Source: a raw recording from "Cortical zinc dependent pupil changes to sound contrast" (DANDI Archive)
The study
The authors play awake head-fixed mice background sounds of equal mean level but low or high contrast (narrow or wide spread of sound levels), image auditory cortex and film the pupil. They ask whether contrast changes pupil diameter and whether this depends on zinc released at cortical synapses, using the extracellular zinc chelator ZX1, ACSF vehicle, and mice lacking the zinc transporter ZnT3.

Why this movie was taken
It is one of many trials, not chosen for what it shows, and may be uneventful. Male wild-type C57BL/6J mouse AA0312, 44 days old, after cortical ZX1 infusion. Two-photon imaging of right auditory cortex; viral GCaMP6f (CaMKII promoter, mainly excitatory neurons) brightens as calcium rises with firing. Left: fluorescence. Right: dF/F against each pixel's 25th percentile in the clip, black -11.2% to white +89.5%; field-wide mottling can be the brain shifting in depth. 170 frames at 5 frames/s, 0 to 33.8 s: no sound 0-4 s, high-contrast random chords (40-70 dB) 4-14 s, low-contrast chords (50-60 dB) 14-24 s, then no sound. Authors' motion correction; three-frame smoothing; bleaching uncorrected. Scale not recorded; orientation uncertain; no pupil values given for this trial.

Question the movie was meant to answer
Does fluorescence in auditory cortex change with sound or its contrast after zinc chelation, and where?

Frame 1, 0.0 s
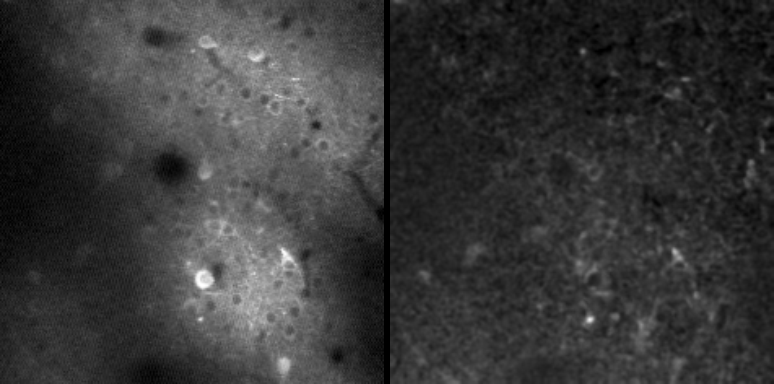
This patch of auditory cortex is a network of mainly excitatory neurons embedded in neuropil, the felt of dendrites and axons through which they exchange glutamate. Thalamic and cortical inputs drive them during sound, local inhibitory cells restrain them, and spiking lets in calcium, which brightens GCaMP6f. In other work, many cortical glutamate terminals load zinc into vesicles through ZnT3, and the zinc they release modulates NMDA receptors and neuronal gain. Here ZX1 should be mopping up that extracellular zinc, so the trial asks how the network follows high- and then low-contrast sound without much of it.

At this moment, before any sound, the network is quiet but not silent. Several somata appear as rings because GCaMP is largely kept out of the nucleus; small dark discs are probably unlabelled cell bodies, and the larger voids and dark branching tracks probably blood vessels. One soma is much brighter than its neighbours, which may reflect strong expression rather than firing. dF/F is low across most of the tissue, with modest rises in a compact spot near that soma, an elongated process and a few faint rings. These suggest sparse spontaneous calcium activity, although a small depth shift could also light up such thin structures.

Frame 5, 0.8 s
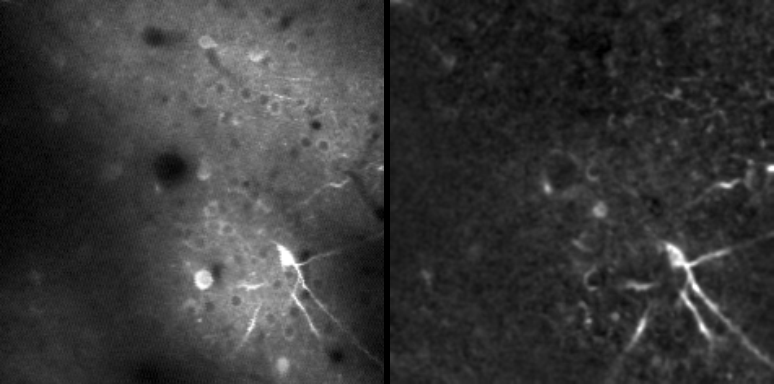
Still in silence, one neuron fires, most probably in a strong burst, and calcium fills its dendritic tree. The earlier "elongated process" is this cell's soma and first dendrite. The soma's dF/F climbs from about 38% to 74% in 0.8 s, where its signal nears the recording's ceiling, so its true peak is hidden. Dendrites begin to emerge within 0.2 s, and the best-focused segment rises from about 12% to 61%. Calcium entering with back-propagating spikes would light soma and branches together like this.

Separate segments nearer the brightest soma rise over the same few frames and may be parts of the same arbor; a wavy process farther off lags slightly and may belong to another cell. A small depth shift also contributes in the first 0.4 s: nearby rings change pattern and the compact spot fades. The surrounding fine texture changes only modestly, so refocusing alone is a poor explanation for a whole tree appearing. Most neuropil stays near baseline, so this is one or a few active cells, not a population-wide response.

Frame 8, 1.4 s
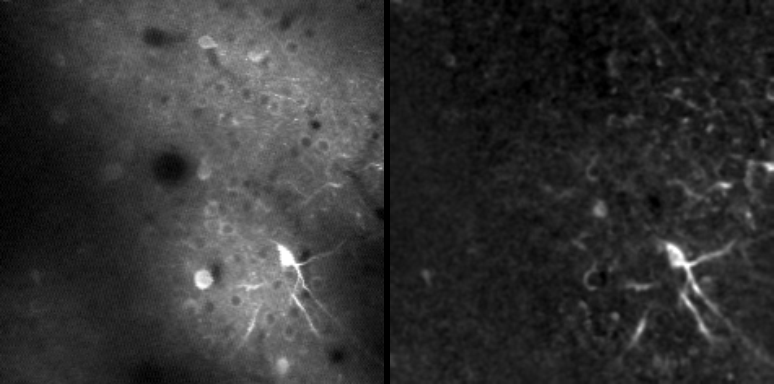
The neuron's dendrites are starting to clear their calcium while its soma stays bright, and sound has not yet begun. The branches peak at about 0.8-1.0 s; by 1.4 s the brightest segment has fallen from about 61% to 42% dF/F and the detached segments by about a third. Thin dendrites clear calcium quickly because their surface is large for their volume. The soma holds near the recording's ceiling, so it could be firing on, clearing slowly, or declining unseen.

The wavy process farther off peaks a little later, near 1.0-1.2 s, and gains a second, curving strand, so a second active cell is possible. The side dendrite loses its straight distal stretch, and the spot beside the large, probably vascular void fades within 0.6 s of peaking. Fine texture around the arbor is almost unchanged over this step, which favours falling calcium over processes leaving focus, though some small refocusing near the dark vascular track cannot be excluded. The neuropil shows no shared rise.

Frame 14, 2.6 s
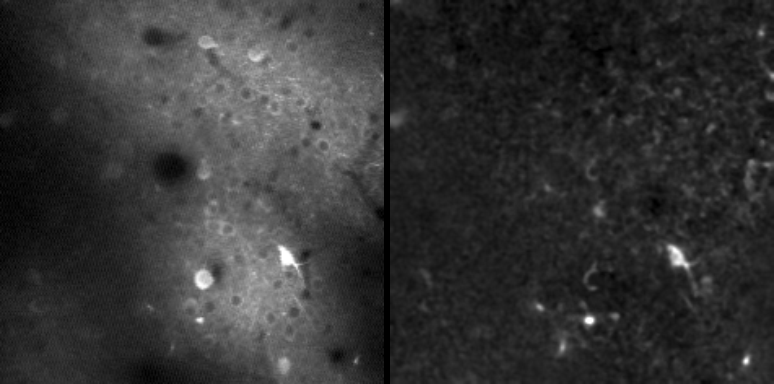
The bright neuron's dendrites finish a calcium transient while other small structures take their turn, all before any sound. Between 1.4 and 2.2 s the best-focused dendrite falls from about 42% to 8% dF/F, and the detached segments fade with it, leaving the soma and a proximal stump. A fall over about a second fits GCaMP6f after a burst. The soma stays near the recording's ceiling, so its own decline may be hidden.

A small round soma beside the dendrites brightens by 1.6 s, peaks near 1.8-2.0 s at close to 40% and drops by more than half by 2.6 s, probably a brief burst in a second neuron. A short process near the large void is brightest around 1.8-2.0 s. Compact spots below the brightest soma and near the field's edge then climb together and are still near their peak at 2.6 s; they are probably thin processes cut in cross-section, and their shared timing suggests one cell or co-active inputs.

Fine texture changes little meanwhile, so depth drift is a minor contributor. The activity is sparse and spontaneous, with no coordinated neuropil rise.

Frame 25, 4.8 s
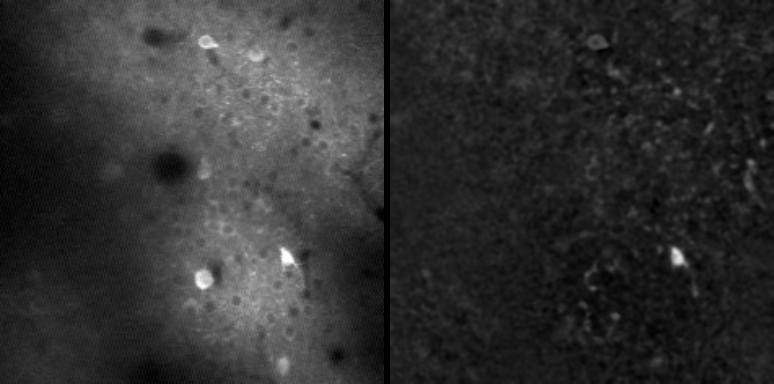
The network shows no shared response in the first 0.8 s of high-contrast sound: from 4.0 s the neuropil has no coordinated rise, and the lower patch dims by a few percent. Some other animals' trials of this kind show a rise of nearly 3% in that window, so a clear onset burst should have been visible, though sparse or weak responses could be missed.

Spontaneous events end first. A compact profile beside the large void peaks at 3.2 s near 80% dF/F and is down to about a third of that by 4.0 s, before sound could act. The spots below the brightest soma and at the field's edge fade over the same second or two, and the small soma beside the dendrites returns to baseline. These courses fit brief calcium rises in thin processes better than drift, since nearby texture stays stable. The bright neuron keeps its soma.

Around sound onset a rounded profile below the void's side of mid-field, probably a soma, fades. The ring-shaped soma beside the upper vascular track starts to brighten by 4.4 s and gains about 17% by 4.8 s. That could be an evoked calcium rise beginning within 0.4 s of onset, but the track blurs simultaneously, so refocusing is about as likely.

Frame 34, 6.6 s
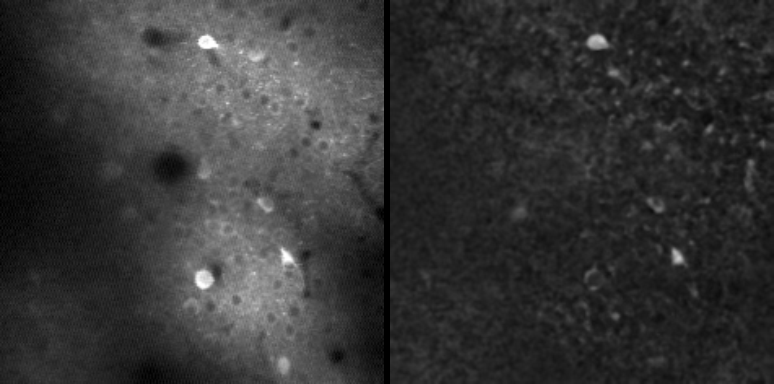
A few neurons now appear to be raising their calcium during the high-contrast chords, while the network as a whole still does not. The ring-shaped soma beside the upper vascular track climbs from 4.8 to 6.6 s, and its dim centre fills in as it nears the recording's ceiling. The track and the large void hardly change meanwhile, so I now favour a real calcium rise over the refocusing I ranked equally before. A ramp this slow would fit repeated spiking, with calcium building up faster than it is cleared, rather than one onset burst. Because the climb began within about half a second of sound onset, sound drive to this cell is plausible.

A mid-field soma joins later, starting near 5.6 s, showing as a ring by 6.0 s and more strongly by 6.6 s; it lies apart from the rounded profile that faded around sound onset. A faint, blurred soma below the void rises from 5.2 to about 6.0 s, then holds. The bright neuron near the dendrites declines. These staggered courses argue against a shared sound-locked response; spontaneous firing, arousal or residual drift could also contribute, and one trial cannot assign a role to zinc chelation.

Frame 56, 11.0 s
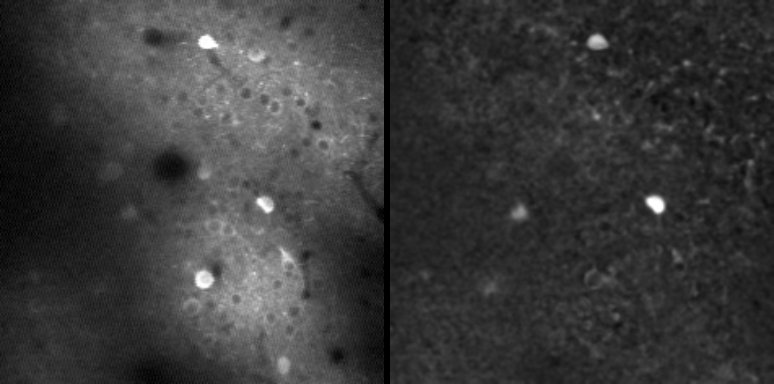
The mid-field neuron is now the most strongly active cell on view, while the network still shows no shared response about 7 s into the high-contrast chords. Its soma climbs in stages: from a faint ring at 6.6 s to about 55% dF/F at 8.0 s, a pause, then a jump to near the display ceiling by 9.2 s, where it stays with one shallow dip, so any further rise would be hidden. Successive bursts, with calcium entering faster than it is cleared, would fit this. The blurred soma below the large void rises until about 8.4-9.2 s and then roughly holds, and another faint soma farther below brightens around 8.0 s. The soma beside the upper vascular track levels off by about 7 s, but close to the recording's ceiling, so its plateau need not mean steady calcium.

The triangular neuron near the dendrites declines slowly, then drops sharply between 10.2 and 11.0 s. Because fine neuropil texture and the outlines of other cells change at the same step, that drop is probably mostly refocusing. The mid-field signal survives it, supporting real calcium, but its slow, late course does not establish a link to sound.

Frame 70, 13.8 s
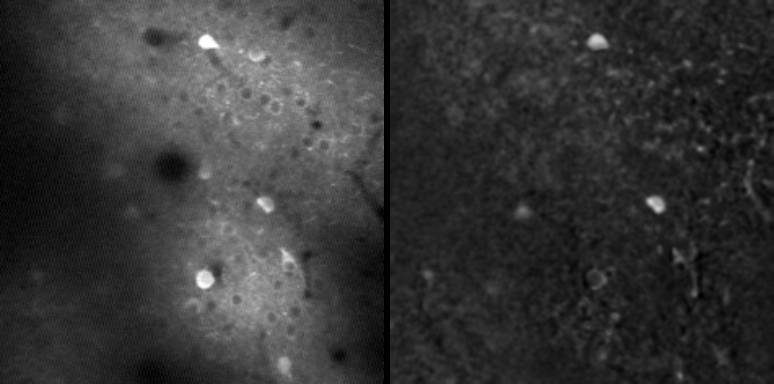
The mid-field neuron now seems to be winding down while the high-contrast chords still play, so its activity does not simply follow the sound's presence. Its soma stays near the display ceiling until about 12.0 s, then dims gradually to 13.8 s. GCaMP6f usually decays faster than this after brief firing, so spiking probably tapers rather than stops at once. The soma below the large void and the fainter soma farther below lose about half their signal between 11.0 and 12.4 s, partly recover by 13.2-13.4 s and then slip again. The soma beside the upper vascular track dips at 12.0-12.4 s and is back by 12.8 s. A dip shared by three separate cells suggests a small depth change or a common input; the mid-field decline outlasts it and is more likely its own.

From 13.6 s the tissue starts to move. By 13.8 s the triangular neuron is reappearing, bright streaks form along two dark, probably vascular tracks and a rim outlines the brightest soma. Unlabelled vessels cannot report calcium, so this is displacement, coming just before the contrast switch and complicating any transition response. The neuropil shows no shared rise at this point.

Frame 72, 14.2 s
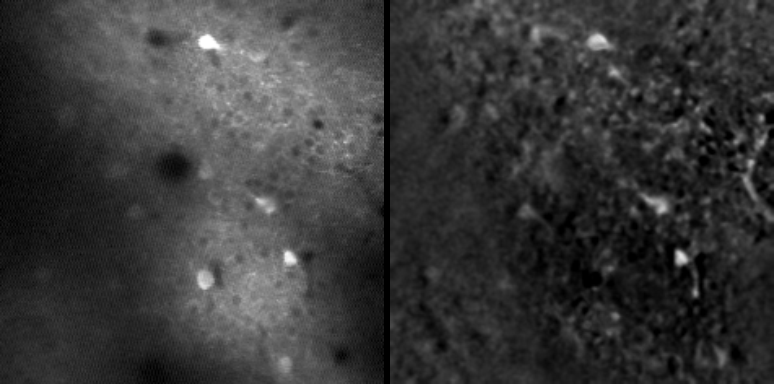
The cortex is shifting sharply to another depth as the chords switch to low contrast at 14.0 s, so no neuronal response to the switch can be read yet. From 13.8 to 14.2 s the mid-field soma shrinks and gains a tapering extension, probably the base of a dendrite. The soma below the large void also reveals a thin process. Meanwhile, the brightest soma narrows and falls below its baseline, many ring-shaped cells vanish, and the edge vascular track fills with label. Firing could not reshape these cells or brighten an unlabelled vessel.

The triangular neuron becomes compact and bright, which could include calcium entry, but its timing matches the shift. The neuropil turns into mixed bright and dark patches rather than rising together.

The displacement has two parts. A slight one was already visible at 13.6 s, too early for the three-frame smoothing to have spread it back from the switch, so the animal was probably beginning to move by itself. The much larger one comes at and after 14.0 s, and a startle or arousal reaction to the sound change may have added to it.

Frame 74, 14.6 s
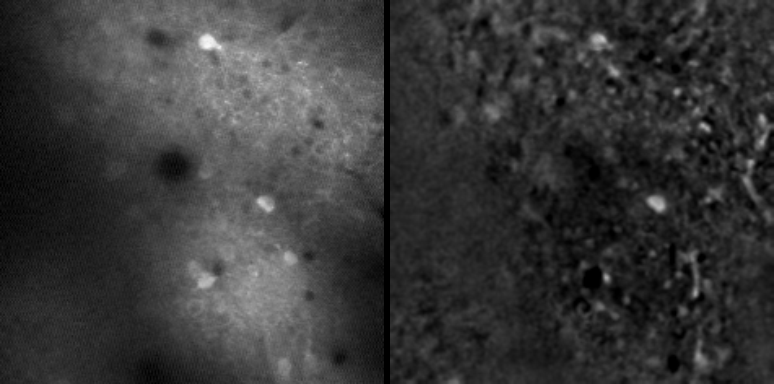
The cortex is still moving through new depths 0.6 s into the low-contrast chords, and this continuing shift hides any cellular response to the switch. The triangular neuron holds steady to 14.4 s, then drops to near baseline by 14.6 s, its bright soma replaced by a paler, rounder profile while the slender process beside it stays visible. GCaMP6f would usually dim more gradually after strong firing, so the soma has probably slipped out of focus; this weakens the calcium entry I allowed for at 14.2 s.

Over the same step, the mid-field soma loses its tapering extension and becomes compact, the brightest soma breaks into a lobed outline, and the soma below the large void fades with its process. The mid-field cell and the soma beside the upper vascular track remain above baseline, the latter more weakly, so both could still hold raised calcium. The neuropil shows no shared rise.

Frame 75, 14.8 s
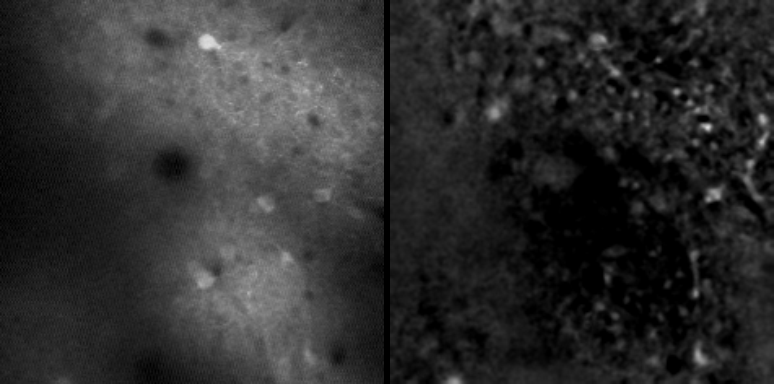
The cortex is still moving 0.8 s into the low-contrast chords, and this step probably carries the mid-field neuron out of focus rather than silencing it. Between 14.6 and 14.8 s its soma falls from clearly above baseline to near it, leaving a paler outline. GCaMP6f can decay quickly, but a soma beside the right-hand vascular track sharpens into an angular profile over the same step, while another near the lower edge disappears. The raised calcium I allowed for in the mid-field cell at 14.6 s can therefore no longer be followed.

Neuropil across the middle and lower field also drops below its baseline, and the dim band between the two labelled regions widens. Reduced synaptic drive or inhibition could lower neuropil calcium, but a patchy fall alongside changing cell outlines fits a less strongly labelled or more shadowed depth better. It should not be read as adaptation to low contrast or as an effect of zinc chelation.

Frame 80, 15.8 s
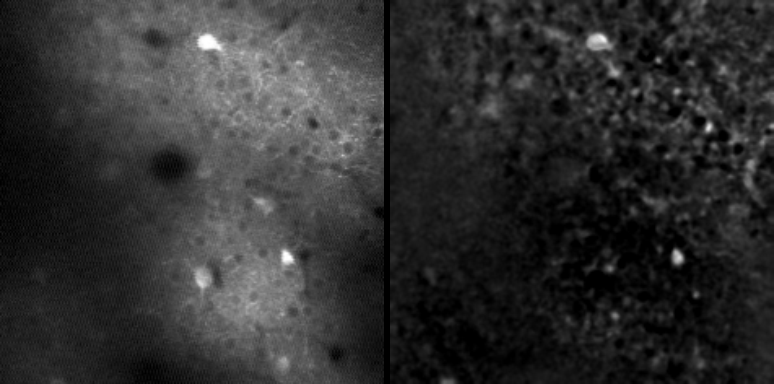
The cortex now appears to be moving back toward an earlier depth, so the changes 1 to 1.8 s into the low-contrast chords still mostly reflect position. The mid-field soma fades by 15.2-15.4 s and returns faintly by 15.6-15.8 s. The soma beside the upper vascular track nearly loses its signal at 15.0 s and regains it by 15.4 s, a swing too fast in both directions for calcium alone. Between them in time, a dark, probably vascular track crosses the lower patch at 15.2-15.4 s and fades again. Firing cannot make an unlabelled vessel come and go.

What is probably the triangular neuron recovers between 15.0 and 15.2 s and holds, supporting the view that it had slipped out of focus. The brightest soma is dimmest at 15.2 s, then climbs and shows a thin descending process by 15.6-15.8 s; calcium could contribute, but many dark discs, probably unlabelled somata or label-free nuclei, sharpen alongside it. The mid-field soma returns with little dF/F, so its calcium may have fallen, or it may be only partly in focus. Neuropil recovers partway toward baseline, weakening any adaptation reading.

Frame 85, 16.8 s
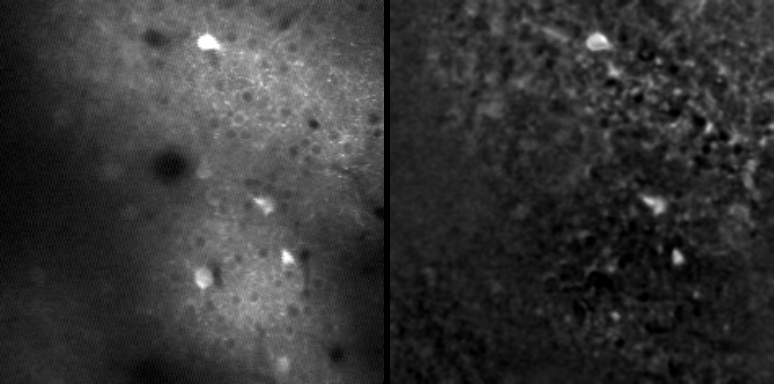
The mid-field neuron may be raising its calcium again, 2 to 2.8 s into the low-contrast chords, while the cortex settles more gently toward an earlier depth. Its soma rises in steps from about 14% dF/F at 15.8 s to about 46% at 16.8 s. The triangular neuron dims slightly over the same second, so a shared brightness change cannot explain the whole rise, and renewed spiking would fit.

Refocusing probably still contributes. The brightest soma, still below its baseline, gains about a tenth in fluorescence and loses most of its descending process, ring-shaped somata become clearer in the upper patch, and the mid-field cell regains a tapering extension like the one seen during the 14.2 s shift. The low dF/F at 15.8 s therefore need not have meant that the cell's calcium had fallen. The soma beside the upper vascular track sits at the recording's ceiling, so its apparent steadiness is uninformative.

Neuropil in the middle and lower field creeps back toward baseline without an abrupt coordinated rise, further evidence that its dip was positional. A late change in one cell does not establish a response to low contrast or an effect of zinc chelation.

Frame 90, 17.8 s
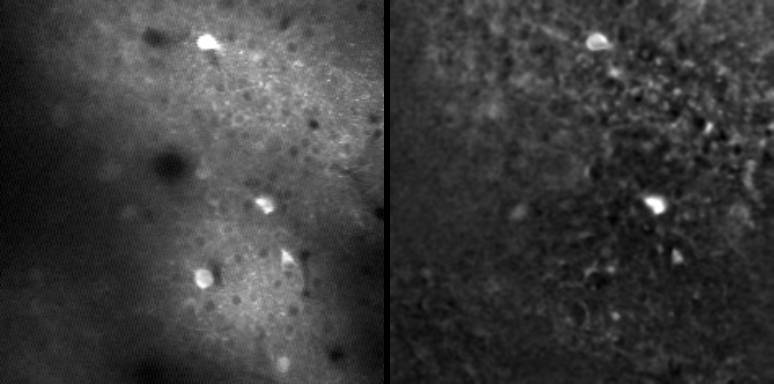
The mid-field neuron's calcium is probably climbing further 3 to 3.8 s into the low-contrast chords, strengthening the case for renewed firing. Its soma brightens from about 46% dF/F at 16.8 s to nearly 80% by about 17.6 s, then holds, as repeated spiking could produce. The tapering extension shortens and the soma rounds, and the brightest soma gains a further tenth or so in fluorescence, so some slow refocusing continues and may add to the rise. The triangular neuron falls over the same interval, which a common brightening would not produce.

A faint soma below the large void, probably the blurred cell that rose during the high-contrast chords, emerges by 17.2 s, is clearest around 17.4-17.6 s and dims slightly by 17.8 s. A small calcium rise would fit, but so would drift. The angular soma beside the right-hand vascular track fades, while the prominent soma in the upper patch stays pinned at the recording's ceiling and cannot show change.

The lower neuropil keeps returning toward baseline without a shared surge. The mid-field cell has now been bright under both contrasts, late each time, which suggests spontaneous or state-related firing as readily as sound drive.

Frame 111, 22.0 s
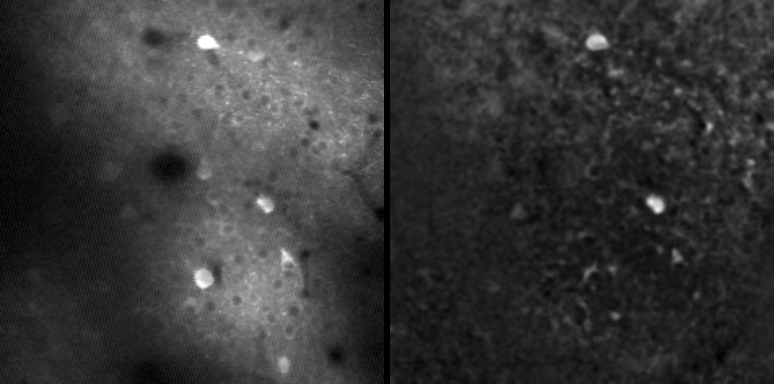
The mid-field neuron sustains its raised calcium for about 3 s more, then begins to decline by 22.0 s while the low-contrast chords still play. Its soma dips at 18.2-18.4 s, stays near the display ceiling from about 19.0 to 21.2 s, and is clearly dimmer by 22.0 s, as tapering spiking would produce. The faint soma below the large void follows a similar course: weaker at 18.4 s, strongest near 19.8 s with a smaller second peak around 20.8 s, then fading to a quarter of its peak. The two could share input or a change in arousal.

Position or a common light change could also couple them. The whole field brightens slowly until about 19-20 s and then loses about 5% by 22.0 s, most strongly around the upper patch. Unlabelled vessels swing by as much, so this reflects out-of-focus light at least in part, from slow drift or from calcium rising in neuropil above or below. The mid-field decline is several times larger, so it probably includes falling calcium. The triangular neuron changes little after about 19 s, and the prominent upper soma remains largely at the recording's ceiling. Neither the cells nor the slow swell marks a sound transition.

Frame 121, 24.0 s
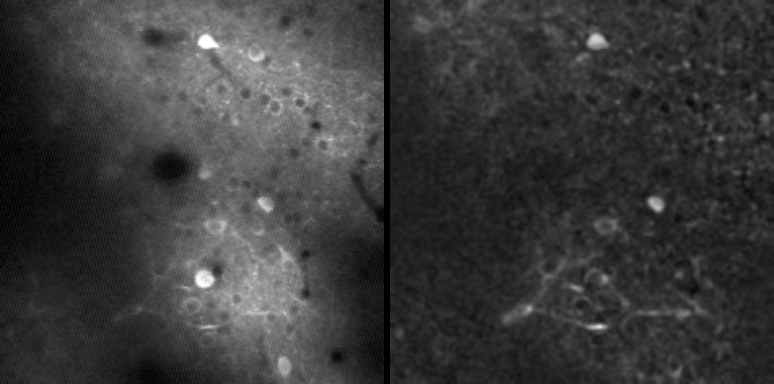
A connected set of dendrites in the lower patch has probably just filled with calcium, after almost 2 s of slow depth drift. Until 23.6 s these branches are absent; they are faint at 23.8 s, and by 24.0 s several long processes and a ring-shaped soma have lit up together. The mid-field soma and the nearby vascular tracks change little over that step. A regenerative dendritic calcium event, perhaps in the apical tuft of a deeper pyramidal cell, or back-propagating spikes would fit. Whether the soma owns these branches, or several cells fired together, is unclear.

A depth shift accompanies the event: fine texture across the field changes more over these frames than in the preceding seconds, and a soma near the brightest one opens into a fuller ring. The whole field also brightens by about 3% from 23.4 to 24.0 s, most in the lower patch around the lit branches, so a small shared neuropil rise or the shift itself may be adding light.

Before this, the triangular neuron fades while vascular tracks sharpen, consistent with drift, and the mid-field soma dims modestly. Sound ends at 24.0 s, but smoothing and frame timing blur the order by about 0.2 s, so an offset response can be neither claimed nor excluded.

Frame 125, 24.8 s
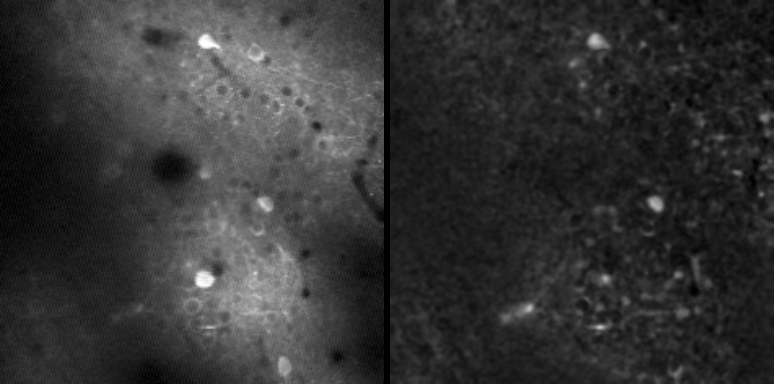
The dendritic event in the lower patch peaks just after the sound ends and then starts to fade, a course that fits one brief calcium transient overlaid on a depth change. Its branches are brightest around 24.2-24.4 s and have fallen to about 60% of peak by 24.8 s, compatible with GCaMP6f decay after a short burst. A thick stem at the patch's edge, where several branches converge, stays lit longer, at about three quarters of its peak. This makes a single neuron's trunk and branches more likely than several cells firing together, and points away from the ring-shaped soma as their owner. That soma loses its lower rim by 24.4 s while the trunk is still bright, and another dark-centred profile emerges beside it by 24.6 s, so refocusing removes some structure too.

The brief field-wide brightening crests at 24.0-24.2 s and is lost by 24.8 s. It could be a weak population response to sound offset or the tissue shift; it is no larger than other swings in this clip. The soma beside the upper vascular track, raised since early in the sound, begins to fall, from about 52% to 42%, while the mid-field soma stays bright.

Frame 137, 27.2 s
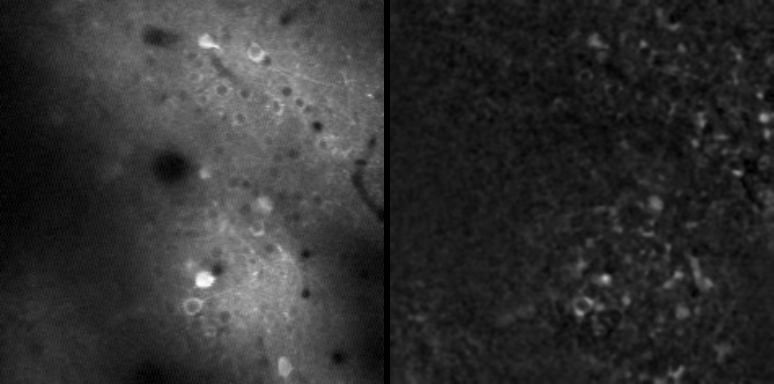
A ring-shaped neuron next to the brightest soma has just fired, probably in a brief burst, giving the clearest single-cell calcium transient of the clip. Its unlit outline is already in focus at 26.0 s; its cytoplasm lights by 26.4 s around a still-dark nucleus, peaks at about 26.6 s and falls to roughly half by 27.2 s. A thin process running from it into the patch appears along with the rise and is nearly lost at 27.2 s, as expected if spikes also brought calcium into a dendrite. The brightest soma, nearby profiles and fine texture hardly change, so refocusing is unlikely. Starting more than 2 s after the sound ended, this looks more like spontaneous firing than an offset response.

Meanwhile, the soma beside the upper vascular track loses about two thirds of its remaining signal, from about 42% to 14% dF/F, the second half of a fall that began as the sound ended. The mid-field soma fades more gradually, probably as its spiking tapers, although its blurring outline allows some drift. The thick dendritic stem loses most of its signal by 25.6 s, completing the earlier event. The neuropil shows no shared change.

